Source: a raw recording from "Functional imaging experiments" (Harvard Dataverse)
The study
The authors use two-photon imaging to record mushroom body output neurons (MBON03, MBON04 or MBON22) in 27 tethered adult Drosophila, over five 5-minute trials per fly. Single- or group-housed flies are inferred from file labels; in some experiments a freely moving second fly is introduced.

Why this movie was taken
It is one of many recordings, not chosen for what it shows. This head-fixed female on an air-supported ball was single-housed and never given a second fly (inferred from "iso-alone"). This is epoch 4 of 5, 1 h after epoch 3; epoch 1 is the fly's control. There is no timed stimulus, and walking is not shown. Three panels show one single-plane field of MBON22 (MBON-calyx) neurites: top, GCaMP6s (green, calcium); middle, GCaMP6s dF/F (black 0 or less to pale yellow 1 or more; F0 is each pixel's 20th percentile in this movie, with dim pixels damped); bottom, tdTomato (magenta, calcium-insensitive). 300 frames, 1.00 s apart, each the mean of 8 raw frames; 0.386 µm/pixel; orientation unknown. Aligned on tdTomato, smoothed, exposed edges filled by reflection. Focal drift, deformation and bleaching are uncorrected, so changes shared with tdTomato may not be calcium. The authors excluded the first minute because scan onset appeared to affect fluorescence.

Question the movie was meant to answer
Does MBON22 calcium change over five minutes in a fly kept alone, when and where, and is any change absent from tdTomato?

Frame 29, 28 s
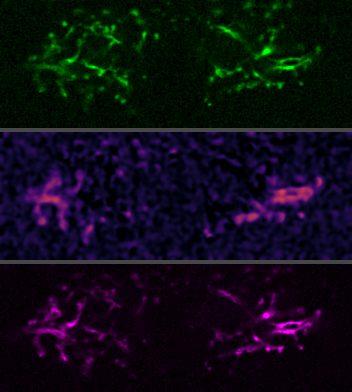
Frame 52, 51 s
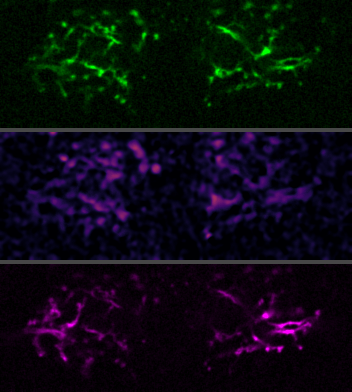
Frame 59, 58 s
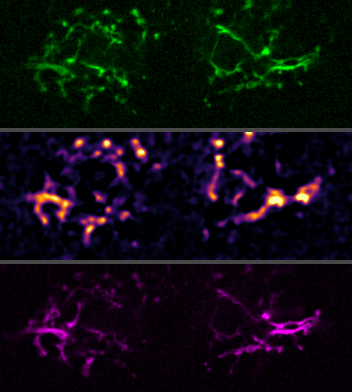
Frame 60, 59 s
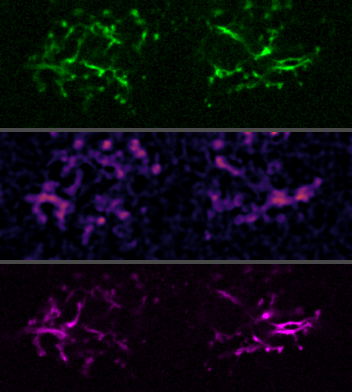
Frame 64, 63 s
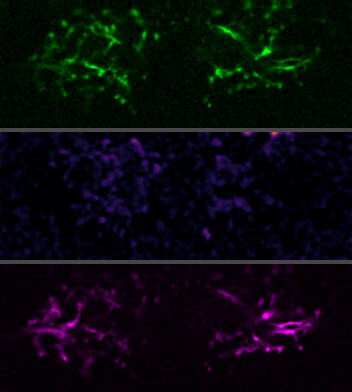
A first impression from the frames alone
Two intermingled sets of calycal dendrites have separate calcium histories and different GCaMP6s-to-tdTomato ratios. Frames: at 17, 34, 74 and 76 s the lateral branches are raised in dF/F while medial neurites lie at or below F0. At 292 and 301 s the pattern is reversed. tdTomato shows nearly the same branches each time. The notes measure near-zero correlation between the sets after slow trends are removed, and about a threefold lower GCaMP6s-to-tdTomato ratio laterally with few intermediates. The background treats the field as one neuron type. Inference: a second labelled neuron with its own reporter balance would explain both the ratio and the dynamics. Regional Kenyon cell drive and lower resting calcium within one MBON22 remain possible. If there are two neurons, a whole-calyx average would mix two cells.

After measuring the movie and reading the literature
Two neurite sets with separate signals and reporter balance
In one fly whose recording is labelled as a single neuron type, neurites fell into two sharply separate sets by the balance of their two fluorescent reporters in all 5 recordings, and only one set showed strong calcium fluctuations, nearly identical on both sides of the brain; whether these are two kinds of neuron is untested.

What would settle the cause could not be done here: no tracing, soma count, construct information or second fly is available. The claim is limited to one fly, five epochs.

In 5 of 5 epochs the neurites form two classes by green-to-red ratio, 3.3- to 4.1-fold apart, with 7-9% of pixels in the middle half of the gap. The tdTomato-rich class is lateral and the GCaMP-rich class more medial, on both sides. The lateral class carries a strong calcium signal shared by the two sides: r 0.97-0.99 in 5 of 5 epochs after red and focus are regressed out. In the main movie the medial class shares its own smaller signal (r 0.91), and same-side cross-class correlation is 0.10. The first reader's frames hold, except that at frame 35 the medial class is slightly raised.

A pixel's green correlation with the opposite side's lateral trace identifies its class at AUC 0.947-0.998, against 0.58-0.72 for red; a threshold set on the left correctly classes 2123 of 2184 right-side pixels in the main movie. Clustering on red-normalised time courses also reproduces the classes in every epoch, in both halves and sides.

Several results limit this. Clustering green alone without a reference succeeds in only 1 of 5 epochs, because the medial class fluctuates little and motion matters. Its left-right agreement in epochs 1-2 is only 0.18 and 0.43 before red regression, and cross-class correlation reaches 0.37 in epoch 2 even afterwards. Ratio varies with position inside the lateral class in epochs 1-2. Intermediate pixels fit a two-signal mixture well only in epochs 4-5, and just 28-60% lie close to both classes.

Two labelled populations fit best, about 70%. Extra cells are known to appear in split-GAL4 lines depending on reporter and insertion site, although this driver is unknown. One cell pair with two compartments remains at about 20%. The left and right MBON22 cells are unlikely to be the two classes, because mirror-image cells should swap position across the midline. Whether the field is calyx, or the crepine where MBON22 terminals run bilaterally, is open.

Averaging, smoothing, alignment and display scaling could alter widths and fold values but do not explain the interleaved classes with matched sides. Practically, a whole-field average would blend a fluctuating signal with a slower one. Whether the authors' masks do so is unknown, since their paper was not found. The nearest paper opened, PMC4273437, supplies the anatomy and the off-target precedent; the ratio classes and their time courses in this fly are what remain new.

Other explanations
1. One MBON22 pair with two compartments differing in calcium and reporter distribution (for example membrane against cytosolic reporters). For: position-related ratio spread in the low class, apparent junction spots, unknown constructs. Against: two peaks with 7-9% between; thick and thin branches in both classes. About 23%.
2. The classes are the left and right MBON22 cells, whose terminals reach the crepine on both sides. For: left-right r 0.97-0.99 within the low set would follow. Against: the low-ratio set is lateral on BOTH sides, whereas mirror-image cells should swap. About 5%.
3. Focus or motion. Real jumps exist (for example frames 59 and 109) and motion does dominate unsupervised green-only clustering in four epochs. But the low-set result survives regression of all red traces and focus score and three focus thresholds, and red does not reproduce the classes. About 1% for the whole finding; more for the high set's fast signal in epochs 1-3.
4. Bleed-through. Low-set green varies far more than red; in the main movie high-set red falls about 10% while green rises 25-30%. It may change the exact fold difference, not create the two classes. About 1%.
5. Within-class left-right agreement may reflect one bilateral cell, coupled cells or common drive; 1 s frames cannot separate these.

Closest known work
NEAREST, opened by passages: PMC4273437. Same: gives MBON-calyx (MBON-22, MB-CP1) as one cell per hemisphere with drivers MB622B and MB242A, dendrites in calyx, pedunculus and lateral horn, terminals bilateral in crepine; shows that extra cell types can appear in split-GAL4 lines depending on reporter and insertion site (example MB002B). Differs: no calcium recording or reporter ratio, and its example is another driver. Left as new: the two ratio classes and their separate time courses in this MBON22-labelled fly.
PMC4273436 (opened by passages): lists MB242A as labelling MBON-calyx.
PMC7909955 (opened by passages): connectome; other calyx neurons (MB-C1, PPL201, CSD); passages read contain no physiology.
PMC11778931 (opened by passages): stochastic expression and atypical MBON projections; no MBON22 passage returned.
PMC7541083 (abstract only): compartmentalised activity in APL, a precedent for rival 1 in another cell.
PMC10168698 (abstract only): walk-related brain-wide activity, a possible common drive, not tested here.

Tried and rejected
Rejected as full explanations: focus change, background fluctuation, bleed-through. Judged unlikely: left and right MBON22 as the two classes. Corrected: my earlier statement that time course alone recovers the classes in every epoch was too broad. It used green divided by red, whose pixel noise could also differ by class; green alone clusters unsupervised in 1 of 5 epochs.

Could processing have made it? Averaging 8 raw frames and smoothing can blur classes together and raise correlation between neighbouring pixels, but cannot make distant sides agree at 0.99 while interleaved neighbours do not. Dropping 12 edge pixels, which removes most of any reflected border, left the result. Display gamma was inverted; clipping affects about 0.1% of panel pixels. Per-movie contrast scaling shifts both peaks together, so absolute ratios and their change between epochs were not used. The dF/F panel was not used for measurements. Rigid alignment on red leaves deformation and depth change, and a single plane cannot show how branches connect.

Not accepted: 'calyces' and 'dendrites'. Depth and orientation are unknown and the arbor centres are about 64 micrometres apart at the stated scale (my estimate), so crepine terminals are possible. Opposite start-of-scan changes lie in the excluded minute and were not relied on.

